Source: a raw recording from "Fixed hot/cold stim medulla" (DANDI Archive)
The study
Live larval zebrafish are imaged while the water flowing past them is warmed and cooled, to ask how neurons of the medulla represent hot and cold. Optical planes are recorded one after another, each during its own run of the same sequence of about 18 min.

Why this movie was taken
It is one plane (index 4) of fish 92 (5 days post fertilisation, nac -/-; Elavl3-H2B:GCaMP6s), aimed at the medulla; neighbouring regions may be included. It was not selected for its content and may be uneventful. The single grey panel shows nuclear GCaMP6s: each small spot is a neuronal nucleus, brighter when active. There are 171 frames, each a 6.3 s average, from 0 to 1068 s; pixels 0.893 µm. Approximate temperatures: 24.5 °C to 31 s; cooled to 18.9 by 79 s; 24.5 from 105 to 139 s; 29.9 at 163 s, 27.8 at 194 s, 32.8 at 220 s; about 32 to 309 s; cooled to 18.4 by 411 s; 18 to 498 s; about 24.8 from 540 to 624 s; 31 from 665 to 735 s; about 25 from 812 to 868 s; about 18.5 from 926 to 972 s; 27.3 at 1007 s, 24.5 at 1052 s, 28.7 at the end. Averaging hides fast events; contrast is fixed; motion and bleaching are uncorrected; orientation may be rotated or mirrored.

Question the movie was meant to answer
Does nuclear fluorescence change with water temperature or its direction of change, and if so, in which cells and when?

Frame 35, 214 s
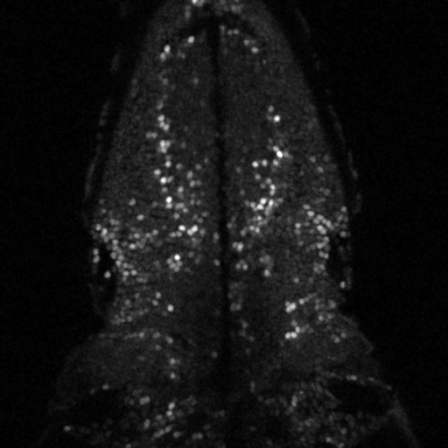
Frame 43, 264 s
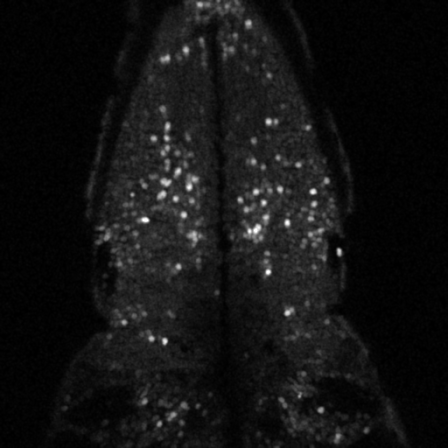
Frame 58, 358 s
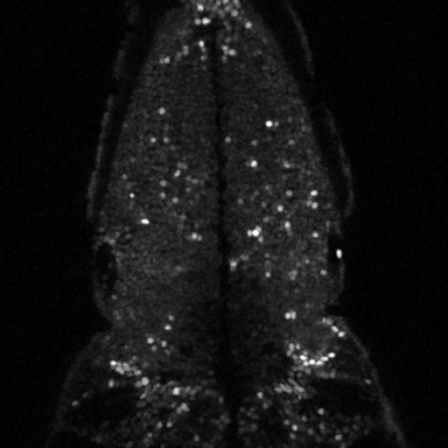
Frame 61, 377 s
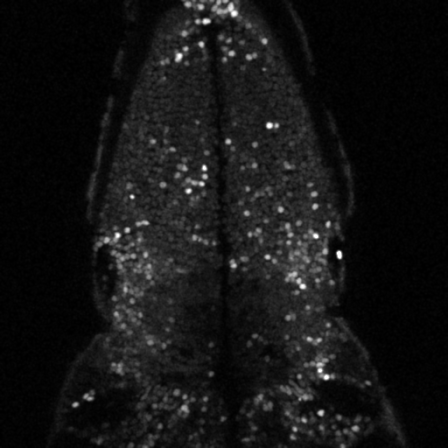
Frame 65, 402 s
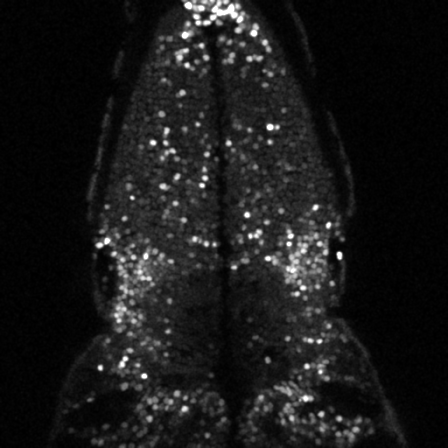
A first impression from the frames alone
A brief column burst follows each of the three returns to the ~25 °C holding temperature. Frames and notes: bursts occur at 107 s (25 °C reached at about 105 s), 565 s (reached by 540 s) and 823 s (reached by about 812 s). The first two returns come from cold and the third from heat, and most cells fade within one or two frames. The third burst is weaker and one-sided. Inference: returning to the acclimation temperature, or the end of a thermal challenge, may release a swim or struggle from either direction. Rebound from cold alone would not predict the third. Three events may still be chance, and a modest rise also occurs at 628 s as warming starts.

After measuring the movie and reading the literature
Hindbrain bursts after cold water warms back
In one young zebrafish, many hindbrain neurons on both sides flared together for about one image, twice, as or shortly after cold water had been warmed back to 25 °C, but the third flare the first reader reported, after hot water had been cooled, was not a comparable event.

Two of three reported bursts are real. At 107 s and 565 s about a quarter of the nuclei in the paired columns of the caudal hindbrain brighten together in one 6.3 s frame; no other frame exceeds 8.5%. Both halves take part, activity stops at a sharp rostral border, and the column is nearly back to its prior level in the next frame. Much the same cells fire twice: 67 shared, 28 expected. Shifts stay under half a pixel. Skin rose 13% at 565 s, against a 9% frame-to-frame sd and a 66% rise in the column.

The event at 823 s is not their equal. It involves 7% of cells, rises elsewhere too, and resembles the bursts no more than a frame at 628 s does. Some burst cells do fire again, so a weak partial event remains possible.

The 'either direction' rule therefore lacks support: 0 of 6 sustained heat returns gave a burst, against 5 of 12 cold returns. That asymmetry is itself not significant (p=0.11). One event cuts the other way: plane 7 of this fish fires the same ensemble at 1055 s, just after a brief heat pulse was cooled to 24.5 °C and as warming began.

Bursts cluster near warming in five planes, 16 of 17 against 6.9 expected (all six planes 16 of 20), and 9 of 9 when moving frames are dropped. Yet only 15 of 42 warming ramps are followed by one. The cold-return rule in held-out planes is 3 of 15 bursts (p=0.07), and smaller events dilute both associations. The windows were chosen after looking, and three fish were seen.

The simplest reading is a motor event, a swim or struggle. Brevity, bilateral recruitment, a repeated ensemble and the weak temperature tuning of its cells favour it over a sensory response. No tail record exists, so this is inference; the trigger is untested, and unlogged flow switching cannot be excluded.

The movie's 15-frame averaging hides order and duration within 6.3 s: it could merge several bouts, or make sequential firing look simultaneous, but could not create a regional doubling absent from the raw data. Display gamma was inverted before measuring. A single plane cannot show how far the event extends in depth.

The nearest opened work is swim-locked hindbrain activity (PMC6134141); only the possible link to rewarming would be new. The record says nothing of it and no source paper was found. Tail tracking over many returns from cold and heat at constant flow would decide.

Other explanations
(a) Return to holding temperature from either direction (first reader): 0 of 6 sustained heat returns, and frame 132 is not an equal burst. One ambiguous case for it: z7 at 1055 s fires the same ensemble as 119 s (63 of 79 cells, 19 expected) just after cooling to 24.5 °C, though warming also starts then. About 10%.
(b) Spontaneous motor bursts with coincidental timing: favoured by 15 of 42 ramps and the non-significant 5/12 vs 0/6; disfavoured by 16 of 17 near warming. About 30%. Compatible with the motor reading.
(c) Warm-sensory onset: frame 28 lights other cells (9 shared, 8.9 expected), burst cells have low hot index, and 565 s lies in a plateau. About 6% here; likely for some fish 76 events (150 and 640 s maps r 0.77).
(d) Motion, focus or flow artefact: unlikely in this movie, about 3%; real around frames 158-160 in several movies, where fish 72 frame 159 is smeared.
(e) Flow or valve switching: not recorded, cannot be excluded; bursts differ by 6-12 s between runs (107/119, 565/571). About 8%.
(f) Cooling calcium surge: wrong phase here; z12 has broad events at 69, 402 and 923 s in late cooling.

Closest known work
Nearest opened: PMC6134141 (passages read), swim-locked hindbrain populations in larvae, including a medial glycinergic stripe across several rhombomeres. Same: hindbrain ensembles active at locomotor bouts (our motor label is inferred). Differs: visual stimulus, tail recorded, no temperature. What would be new is only the possible link to rewarming.
PMC8996001 (passages read): gradual cooling causes a calcium surge in pretectum and hindbrain. Differs: cooling, not rewarming; relevant mainly to the z12 cooling events.
PMC12889612 (passages read): lateral medulla activity related to swim timing and vigor. Differs: visual behaviour.
PMC13121368 (passages read): broad hindbrain activation after acoustic stimuli; cites Palieri 2024 on preoptic temperature navigation (not opened).
PMC9840631 (passages read): flow-based chemosensory imaging; temperature only named as controllable.

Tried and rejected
823 s as an equal event. Either-direction rule (0 of 6 sustained heat returns). Cold/heat asymmetry tested directly: 5/12 vs 0/6, p=0.11, not established. Warming as a sufficient trigger: 15 of 42 ramps. Temperature tuning of burst cells: not preferential. Motion, focus, saturation. Threshold dependence: strong at 10-20% recruitment, weak at 7%. First alignment script failed and was rerun. Searches for the source paper and rewarming bursts found no match.

